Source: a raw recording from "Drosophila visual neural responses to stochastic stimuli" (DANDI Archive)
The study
The authors use two-photon microscopy to image neurons of the motion-detection circuit in the optic lobe of living fruit flies viewing visual stimuli. They alter ion channel expression in single cell types to ask how the timing of excitatory and inhibitory inputs sets the speed tuning of motion detection. Mi1 is one of the excitatory inputs to the direction-selective T4 cells.

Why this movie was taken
It is one of many recordings, made to compare Mi1 responses in control flies with those in flies whose Mi1 potassium channels (eag, slowpoke) are manipulated. This is a female control fly (Mi1_GC6f), no manipulation listed. Mi1 neurons carry GCaMP6f (grey, brighter when calcium rises; 930 nm excitation). One fluorescence panel. The clip is a late excerpt (raw frames 10499-11278 of 11577), 0 to 59.69 s, 195 frames of four averaged raw frames, about 0.31 s apart if the stated 13 Hz is right (a series header says 3 Hz). Faster changes are blurred. The stimulus during the clip is not stored; stripes or uniform flicker are probably stray stimulus light. Stored frames appear motion-corrected, which can leave black margins and jumps; bleaching is uncorrected. Contrast is fixed, scale not recorded, and orientation may be rotated or mirrored. The clip was not chosen for its content and may be uneventful.

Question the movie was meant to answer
Does Mi1 fluorescence change over time in a control fly during a visual stimulus session, and if so, where and with what time course?

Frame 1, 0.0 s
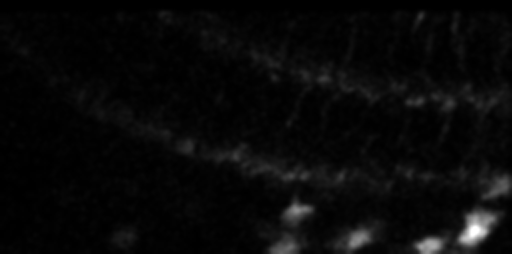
Mi1 neurons repeat once per column across the fly's medulla, each carrying signals from one point in visual space. From other work, each cell body sits in the outer cortex and sends a neurite inward, with arbors in layers M1 and M5 and a terminal in M9-M10. Lamina neurons, chiefly L1, drive Mi1 through a sign-inverting glutamatergic synapse, so Mi1 depolarizes to brightening; its cholinergic output then excites T4 dendrites in M10. Eag and Slowpoke potassium channels would be expected to help repolarize Mi1 and shape how long each response lasts. This control fly shows the timing with those channels unmanipulated.

Here many Mi1 arbors align into two dim, gently curved layers, joined by faint columnar neurites. The bright, rounded bodies beyond one layer are probably Mi1 somata in the cortex, which would make the nearer layer M1 and the farther one M5; neurites continue past M5, presumably toward M9-M10 outside the field. The arbors are patchy and only modestly fluorescent, far dimmer than the brightest somata. That contrast may reflect cell volume and indicator content as much as calcium, so one frame cannot separate resting Mi1 cells from active ones; changes within each arbor over time will.

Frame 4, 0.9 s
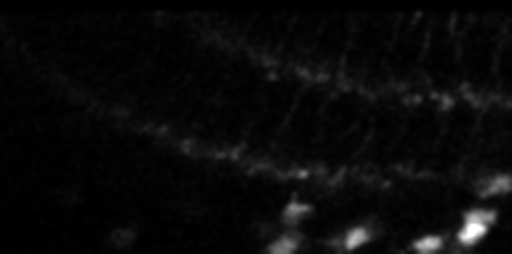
Mi1 arbors gain a little signal in M1 and M5 together over this first second, by roughly 15% in the central columns and those toward the field edge. That is the pattern a weak shared depolarization would give, for example if L1 released less glutamate onto a group of Mi1 cells, but over four frames it stays close to frame-to-frame noise. One small M1 spot above the soma nearest the layer brightens most clearly. The far, faint end of M1 stays very dim, so any rise is weaker or harder to detect there. Thin neurites between the layers fade in and out and some somata change outline slightly, so small tissue shifts add to the variation.

The soma nearest M1 keeps a short process pointing toward the layer, which supports the reading of these bodies as Mi1 somata sending neurites inward. The averaging to 0.3 s would hide faster responses, so the modest rise need not reflect a slow change in Mi1 voltage.

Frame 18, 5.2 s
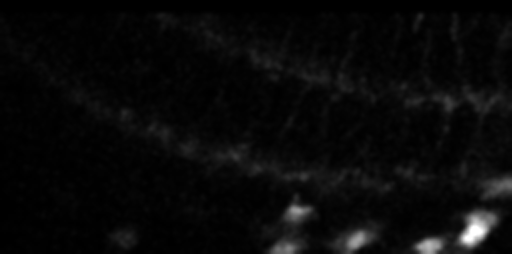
Mi1 cells hold a raised signal in both layers for most of these four seconds, then lose it together. M1 and M5 stay about a quarter to a third brighter than their final level until about 4.3 s, with second-to-second fluctuations, and then fall within roughly 0.6 s. The fall runs through the central and edge-side columns, while M1 toward the faint end scarcely changes. A drop in paired arbors of the same columns fits falling calcium as shared drive ends, as when L1 releases more glutamate and Mi1 repolarizes. The speed suits GCaMP6f decay.

Most larger somata also dim, by a smaller fraction, so calcium may reach the cell bodies, although soma outlines still shift slightly. Faint stray light in tissue-free parts of the frame flickers up to about 4.3 s and then becomes steady. That light probably comes from the visual display, so the raised phase may be a response to a stimulus that ended near 4.5 s. The coincidence is suggestive only, because the stimulus itself is not recorded.

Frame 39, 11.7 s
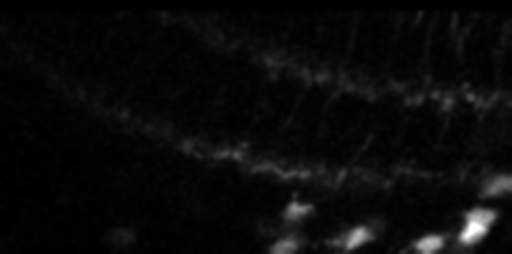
Mi1 arbors stay at a low, steady level until about 9.5 s, then rise in M1 and M5 together, the clearest onset so far. Within about 0.6 s both layers gain roughly a quarter, and by 11.7 s they are about a third brighter than during the low phase. The gain covers the central columns and those toward the field edge, while M1 toward the faint end hardly changes. M1 and M5 arbors belong to the same Mi1 cells, so a joint rise is what depolarization should produce when L1 releases less glutamate. The signal then persists for two seconds, so the drive is sustained or repeated.

The larger somata toward the field edge brighten less, by about a tenth, which could be calcium reaching the cell bodies. Neurites come and go and one slanted fragment appears just above M1 at 11.7 s, so small tissue shifts continue. They do not readily explain a step across so many columns in both layers. Stray display light, steady since about 5 s, begins to flicker again near 10 s, so a visual stimulus may have started.

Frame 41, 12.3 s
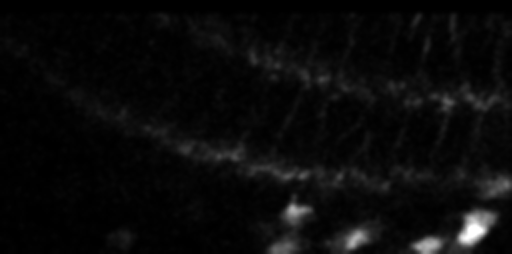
Mi1 arbors keep the raised signal that began near 10 s, so depolarization probably continues across the central and edge-side columns. M1 and M5 both edge slightly higher over these 0.6 s, and the middle stretch of M1 stays bright and continuous. Several neighbouring neurites linking M1 to M5 become clearer too: one below a bright M5 punctum is longer by 12.0 s, and those on either side by 12.3 s. Calcium rising through whole Mi1 cells could brighten neurites along with their arbors, as GCaMP fills both.

Some of the neurite change is probably movement, since the slanted neurite just above M1 fades by 12.0 s while others appear, and the soma at the field edge softens and changes outline. Fibres crossing the imaging plane obliquely would behave this way. The two causes can act together: small shifts change which thin fibres are visible, while the arbors of many columns remain bright. A plateau lasting more than two seconds is too long for GCaMP6f decay after one brief input, so Mi1 is probably being driven repeatedly or continuously.

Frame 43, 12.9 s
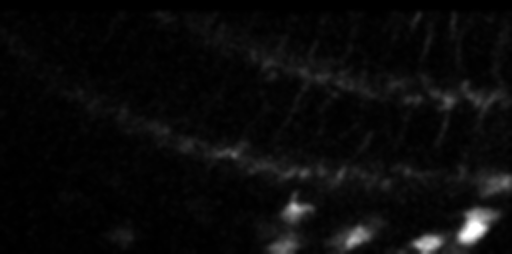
Mi1 arbors stay in the raised state, but its strength shifts among columns. The middle stretch of M1 loses some brightness, mostly by 12.6 s, and is less continuous at 12.9 s, while arbors in M1 and M5 a little nearer the field edge hold or gain signal. Different Mi1 columns view different points, so unequal changes would follow from a patterned or moving stimulus. The layer average remains well above the level before 10 s, so this is variation within a sustained rise and not its end.

The tissue is still shifting slightly. The soma nearest M1 shows a clearer process at 12.9 s, and the bright soma near the field edge changes outline. Among neighbouring neurites, one under a bright M5 punctum persists, the one on one side fades, and the one on the other sharpens just below M5 while its lower part disappears. Such unequal changes along single fibres suggest oblique crossings of the focal plane, so the neurites are poorer calcium reporters here than the arbors.

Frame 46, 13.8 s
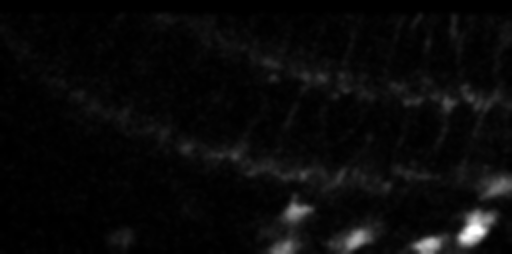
Mi1 arbors begin to lose signal in both layers over this 0.9 s, though they stay above the level before 10 s. M1 in the central columns and M5 above it fall by roughly a tenth, and the brightest soma weakens slightly as well. A partial fall shared by M1 and M5 suggests Mi1 calcium is easing while some drive remains, but over so few frames it cannot be told from the fluctuations seen throughout this raised phase. A short M1 segment toward the field edge becomes more continuous at 13.8 s, so the columns do not all change in step.

The thin neurites behave differently. The fragment midway between M5 and M1 weakens at 13.2 s, returns at 13.5 s and nearly vanishes by 13.8 s, while neighbours nearer the field edge become clearer. Reversals this quick fit fibres slipping through the focal plane, and the brightest soma also becomes notched along its M1-facing side. Movement and a modest calcium decline probably overlap here.

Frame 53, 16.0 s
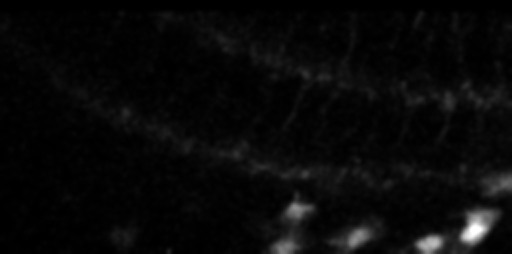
Mi1 arbors in both M1 and M5 drop together, ending the raised phase that began near 10 s. The signal stays fairly high to about 14.8 s, then falls through 15.1 s and reaches its low level by about 15.7 s. The drop is roughly a fifth to a quarter and covers the central and edge-side columns of both layers. A shared fall in arbor calcium is what L1 input would produce as it hyperpolarizes Mi1, for example when a bright or moving stimulus stops. The raised phase lasted about five seconds, much like the tail of the one that ended near 4.6 s, so a repeating stimulus is a reasonable guess.

Several somata dim as well, mostly by a smaller fraction, as they could if calcium also changes in the cell bodies. The reversal in both layers argues against bleaching. Movement continues: the soma at the field edge softens, and the neurite nearest that edge has nearly gone while another beyond M5 sharpens. Those local changes do not readily explain why so many columns fall in both layers at the same time.

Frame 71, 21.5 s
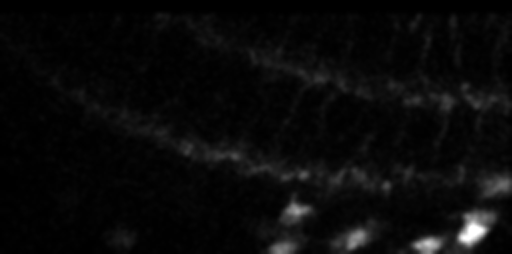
Mi1 arbors enter a third raised phase, with M1 and M5 climbing together after about four seconds at a low level. The layers are lowest around 17.5 to 19.4 s, begin to rise near 20 s, and by 21.5 s have gained roughly half. The central and edge-side columns gain most, with only a small gain at M1's faint end. A joint rise of paired arbors fits a shared depolarization, as when L1 releases less glutamate onto many Mi1 cells. The onset comes about ten seconds after the previous one, and stray display light flickers strongly again from about 19.6 s. The timing makes a visual response the most likely explanation, although the stimulus itself is unknown.

Spread over one to two seconds, the climb is slow for a single flash response and looks more like building or repeated drive. The brightest soma dims during the low phase and brightens with the arbors, so calcium may rise in the cell body too. Neurites keep changing visibility and the faint, distant soma does not follow, so small movements still add local variation.

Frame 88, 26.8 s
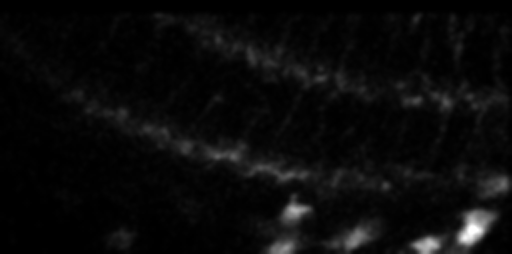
Mi1 arbors first hold the raised state seen at 21.5 s, then produce an abrupt response at the very end of this interval. M1 and M5 stay high, with fluctuations, to about 25 s and sag back by 26.5 s. At 26.8 s M1 becomes a bright, nearly continuous band from above the nearest soma toward the faint end, and M5 brightens over roughly the connected columns. Signal in the strongest stretches nearly doubles within one 0.3 s step, while M1 near the field edge gains only about a fifth. A rise this fast in paired arbors fits depolarization of Mi1 over part of visual space better than tissue drift.

Stray light from the display rises near 24.3 s, stays up for almost two seconds, and falls sharply just before the response. A change in the stimulus therefore probably triggered it. A response to a fall in stray light is unexpected for a cell that depolarizes to brightening, unless these columns saw a different change or rebounded after inhibition. Most somata change little, and a neurite fragment appears between the layers, so a small shift cannot be ruled out.

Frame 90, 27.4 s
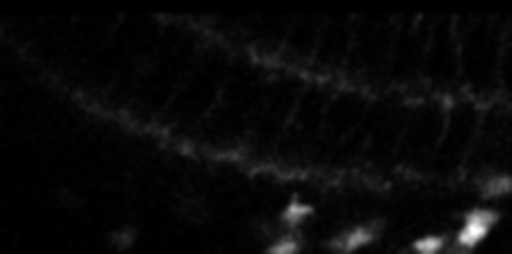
Mi1 arbors lose calcium signal quickly after the peak at 26.8 s, as expected when Mi1 repolarizes. The middle stretch of M1 dims in two steps, at 27.1 and 27.4 s, and M5 weakens over the same 0.6 s. By 27.4 s the arbors have lost almost half of their rise above the level they are approaching. The strands of M1 keep nearly the same winding outline as they fade, and the nearest soma keeps its process toward the layer, so falling calcium in fixed arbors explains this better than movement. Intact Eag and Slowpoke channels may contribute to the repolarization, though four-frame averaging and the indicator's own decay hide the true kinetics.

Arbors somewhat farther toward the faint end brighten slightly longer, peaking at 27.1 s before they fall too. Their small delay could mean that the effective stimulus, or its relay through L1, reached those columns later. Several neurites between M1 and M5 become clearer as the arbors dim, so a minor focal shift may accompany the decline.

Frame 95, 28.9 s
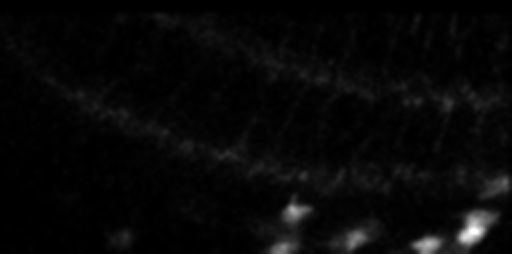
Mi1 arbors keep losing calcium signal in both layers, so the decline noted at 27.4 s was still incomplete then. M1 and M5 fall smoothly together, and by 28.9 s the middle of M1 is a thin, broken band. Counted from 26.8 s, half of the response is gone in roughly 0.8 s and most of it within two seconds. A smooth decay like this fits Mi1 repolarizing after a short input, with GCaMP6f and the averaging slowing what is seen. The neurite below the bright M5 punctum now dims with the arbors, as calcium falling along the whole cell would predict.

The layers end below the level they had just before the response, so the raised state that began near 20 s has ended as well. Most somata dim by about a tenth, less than the arbors. Somatic calcium may fall too, or a little focal drift may add to the loss, since the neurite nearest the field edge loses its lower part by 27.7 s and the edge soma narrows. The loss is strongest in the columns that had brightened most.

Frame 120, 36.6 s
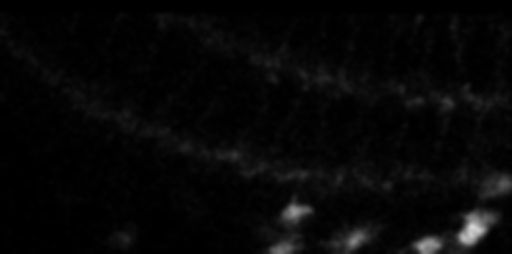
Mi1 cells settle into the lowest state so far, and no new raised phase begins in these eight seconds. M1 and M5 sink together to a minimum around 33 to 35 s, roughly a third below the raised phases, and then recover only slightly by 36.6 s. The earlier rises near 10 and 20 s would predict another near 30 s, yet none appears. Stray display light has stayed low and steady since about 26.5 s. The simplest reading is that the stimulus driving these Mi1 columns stopped or changed, leaving L1 to hold them near rest.

Most somata are dimmer too, by about 10 to 20% compared with 27 s, so the low state is not confined to arbors. Tissue movement adds local changes: M1 arbors at the extreme faint end become traceable to the field boundary by 34.2 to 36.6 s, the edge soma turns broader and softer, and the brightest soma looks mottled. The neurite below the bright M5 punctum shortens and fades, which either movement or low calcium could cause.

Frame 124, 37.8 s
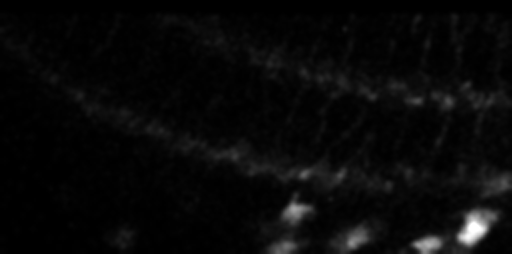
Mi1 cells begin a new joint rise in M1 and M5, probably calcium entering as a group of columns depolarizes. The layers creep up from 36.9 s, then gain sharply by 37.8 s. M5 toward the field edge and the M1 spots above and beside the nearest soma lead, while M1 farther toward the faint end lags. Such a regional onset in both layers fits input reaching some points of visual space first. The neurite below the bright M5 punctum becomes distinct by 37.8 s, with several neighbours and neurites beyond M5, as calcium rising along whole Mi1 cells would predict.

The brightest soma gains about a third and the nearest soma about 15%, and somatic calcium could contribute. Movement probably plays some part, because the edge soma softens slightly and M1's extreme faint end loses clarity as other parts brighten. Stray display light stays low and nearly steady, so this rise has no obvious counterpart in the light that reached the detector. It could come from a stimulus that leaves no such trace, or from activity arising without one.

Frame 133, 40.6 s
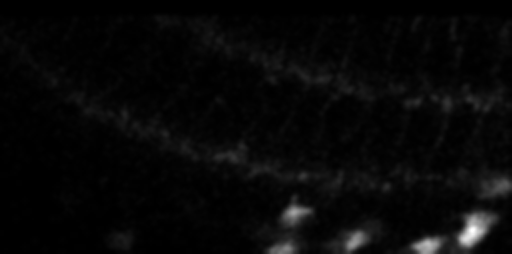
Mi1 arbors carry the rise seen at 37.8 s into further columns before it fades. The M1 spots above and beside the nearest soma lose contrast by 38.2 s, but M1 farther toward the faint end brightens then and stays up to 38.5 s. More central parts of M5 peak at about the same time, after those nearer the field edge. Activity therefore seems to pass from columns near the field edge toward more central ones over roughly half a second, as a feature moving across visual space would cause. A focal shift could also act unevenly, but it would have to affect both layers in a similar order.

Both layers then decline together over about two seconds and are dim and patchy by 40.6 s. Falling Mi1 drive would explain this gradual loss, and the brightest soma weakens with the arbors. Movement is visible as well: the edge soma sharpens into a wedge at 39.4 s just as the neurite nearest it becomes traceable from M5 almost to M1, and both soften afterward.

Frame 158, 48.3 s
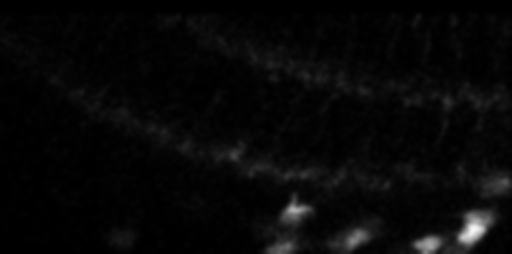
Mi1 cells stay in a low, patchy state for these eight seconds, with no joint M1 and M5 rise like the candidate at 26.8 s. The arbors fluctuate only slightly: M1's middle stretch persists, while M1 toward the faint end and parts of M5 are a little weaker by 48.3 s. Any shared light-driven depolarization was therefore absent, or too weak or brief to survive averaging.

Tissue movement explains the clearest changes better. The edge soma tightens into a wedge by 44.3 to 45.8 s, and at 45.8 s its nearest neurite becomes faintly traceable toward M1, much as the two sharpened together at 39.4 s; the soma is softer and dimmer by 48.3 s. A recurring pairing like this suggests the tissue returns to a similar focal depth. Meanwhile the neurite below the bright M5 punctum weakens around 44.3 to 45.8 s and recovers by 47.1 to 48.3 s, when central neurites fade. Such opposite changes, without matching arbor responses, do not suggest common L1 drive.

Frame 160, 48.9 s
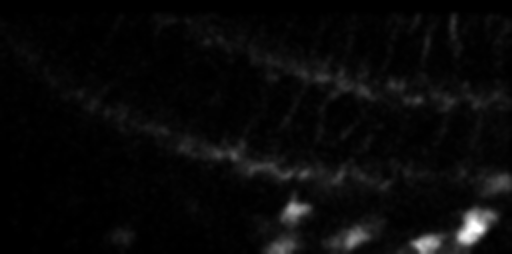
Mi1 columns light up in sequence in both layers, the clearest sign so far of activity travelling across this map of visual space. At 48.6 s the rise begins in M1 just beyond the nearest soma toward the faint end, and in central M5. By 48.9 s it has spread to the M1 stretch above the nearest soma and to M5 farther toward the field edge, with gains of about half or more in 0.3 s. Neighbouring Mi1 cells view neighbouring points, so a feature moving through the scene would depolarize them one after another as L1 relays it.

Several central neurites become traceable between the layers and those beyond M5 sharpen, as calcium spreading through whole cells would predict. The neurite below the bright M5 punctum, in columns the rise has not yet strongly reached, is faint. The brightest soma gains signal and becomes notched, and the edge soma narrows, so slight movement is present too. It would not readily produce the same ordered advance in M1 and M5. The trigger is unknown, because the stimulus is not recorded.

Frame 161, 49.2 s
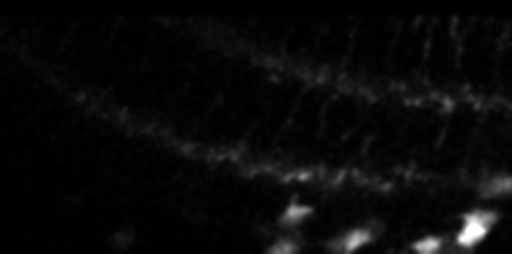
Mi1 activity keeps travelling toward the field edge, and the layers together reach a higher level than at 48.9 s. Within 0.3 s, the M1 arbors where the rise began dim, and central M5 declines. Meanwhile M1 above the nearest soma and beyond it toward the field edge brightens strongly. In M5, the bright punctum nearer that edge and the neurite below it strengthen together, having been faint a moment before. Falling and rising columns side by side are what a moving input should leave behind: Mi1 cells repolarize once it has passed, while the next ones depolarize.

Both layers show the same direction, so separate responses in unrelated columns are less likely than a single sweep. The edge soma broadens again, and it and the brightest soma also gain signal, which could be calcium in the cell bodies. Small movements contribute to the changed outlines, but a return to an earlier focal depth would not explain the ordered advance through both arbors. An object or edge crossing the view is the simplest guess, though spontaneous activity cannot be excluded.

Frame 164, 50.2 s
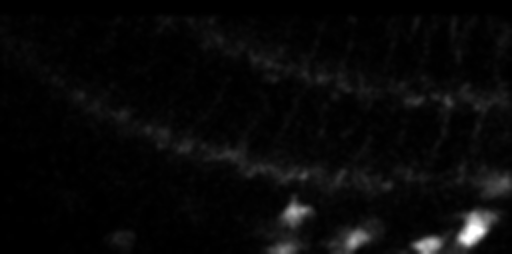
Mi1 arbors lose signal in both M1 and M5 over this second, as the travelling response ends and calcium falls. The M1 spots and the slanted strand above and beside the nearest soma drop most by 49.5 s, then fade more slowly through 50.2 s, keeping nearly the same positions and outlines. Columns closest to the field edge hold their signal until about 49.5 s before they fall, in keeping with the late arrival of the sweep there. Averaged across both layers, half of the rise is lost in about 0.7 s, similar to the fall after 26.8 s. GCaMP6f decay after Mi1 repolarizes would give a decline of this kind, lengthened by averaging and by columns peaking at different moments.

The brightest soma also weakens, while the nearest one does not. Small movements continue, since the nearest soma gains a lower lobe and a neurite close to the field edge becomes clearer as central ones fade. M1 toward the faint end changes little, so the response stays within the columns the sweep crossed.

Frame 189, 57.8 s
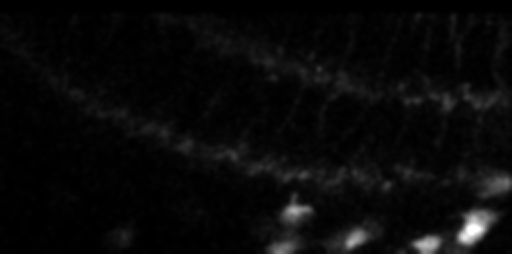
Mi1 cells return to a low state and then respond in a second travelling wave near 56 s. M1 and M5 decline slowly to a minimum around 54 to 55.4 s. From 55.7 s, M1 just beyond the nearest soma toward the faint end brightens first, the stretch above and past that soma follows by 56.3 s, and columns near the field edge peak at about 57 s. M5 shows the same order. The direction matches the wave at 48.6 to 49.5 s, and this crossing takes about a second. Neighbouring Mi1 cells depolarizing in turn fits a feature moving across visual space and relayed through L1, although nothing recorded shows what it was.

The compact M1 spot toward the field edge and the M5 puncta that brighten by 56.6 s belong to the later part of this wave. The brightest soma rises with them, possibly as calcium in the cell body. Signal has partly fallen by 57.8 s but remains above the minimum. Movement continues, since the nearest soma loses its lower lobe and single neurites alternate in visibility without matching their arbors.

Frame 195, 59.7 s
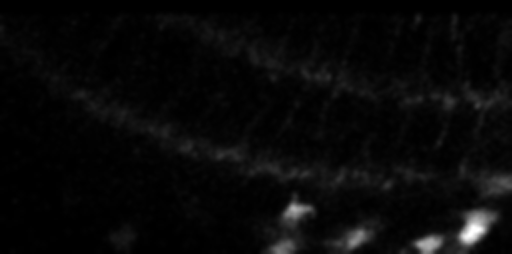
Mi1 arbors drift lower in signal over these last two seconds, by about a tenth, and no new response across many columns appears before the clip ends. M5 and the middle stretch of M1 soften unevenly and are smoother and dimmer by 59.7 s, while the brightest and nearest somata change little. A small fall in arbor calcium fits, but neurites near the field edge become clearer as their M5 puncta weaken. The one below the bright M5 punctum sharpens from 58.2 s, and its edge-side neighbour reaches almost to M1 at 59.1 s, fades at 59.4 s and returns by 59.7 s. Such alternation points to oblique fibres crossing the focal plane.

Over the whole minute, Mi1 fluorescence varies in M1 and M5 together, mostly in the central and edge-side columns. Raised phases up to 4.6 s, from 10 to 15 s and from 20 s gave way to a sharp response at 26.8 s, and later to brief waves near 38, 49 and 56 s. Their shared timing in both layers makes calcium the likely cause. Without the stimulus record, the roughly 0.7 to 0.8 s half-falls cannot be read as the repolarization time of control Mi1.

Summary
Mi1 neurons repeat column by column. From other work, L1 glutamate inhibits them, so brightening depolarizes them and they excite T4; potassium channels should help end each response. Here their arbors form two layers, probably M1 and M5, joined by thin neurites, with somata beyond M1. M1 and M5 rose and fell together throughout. They were raised until about 4.6 s, from about 10 to 15 s, and from about 20 to 25 s, with low phases between, so the cycle was roughly ten seconds. Stray display light flickered more in these raised phases, then dropped near 26.5 s. Central arbors nearly doubled in one 0.3 s step at 26.8 s and decayed by 28.9 s. The ten-second cycle then stopped. After nine low seconds, brief responses came near 38, 49 and 56 s; the last two swept across neighbouring columns in the same direction in both layers. Small tissue movements changed single neurites and some soma outlines, but do not readily explain these joint changes.

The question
Yes. Mi1 fluorescence changes in M1 and M5, mainly in central columns and those toward the field edge. Raised phases were about 25 to 60% above the neighbouring low phases. The 26.8 s response rose within 0.3 s and lost half its height in about 0.8 s; the waves at 48.6 to 49.5 s and 55.7 to 57 s crossed the columns in about half a second to a second. These times assume 13 Hz; at 3 Hz they would be about four times longer. The ten-second cycle and the flickering stray light suggest visual drive in the first 26 s. In another control fly from this dataset, Mi1 signal also cycled about every ten seconds, with larger changes. In earlier work, Mi1 calcium rises to light onset (PMC6845231). Without stimulus timing, the clip does not prove that light caused each response, nor does it measure control Mi1 repolarization, since indicator decay and averaging are included.

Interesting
1. Near 49 and 56 s, activity moved from columns on the faint side of the nearest soma toward the field edge, in order in both M1 and M5. Mi1 cells map visual space, so a moving feature is the simplest guess. Confidence is high that the order is real and low on its cause, because stray light was low by then. Mapping receptive fields, then recording with moving edges, in darkness and with L1 silenced, would separate visual from spontaneous drive.

2. The 26.8 s response followed a fall in stray display light, which is odd for a cell that depolarizes to brightening. The columns may have seen a different change, or rebounded from inhibition. Confidence in the timing is moderate, to within about 0.3 s; the mechanism is a guess. Controlled light and dark steps with L1 and GABA inputs blocked would test it.

3. Several somata, including the brightest, rose and fell with the arbors, by smaller fractions in the raised phases, while others did not follow. Calcium may reach some Mi1 cell bodies, or movement and depth may add to their signal. Confidence is moderate. A calcium-insensitive red marker in the same cells, with known flashes, would separate these.

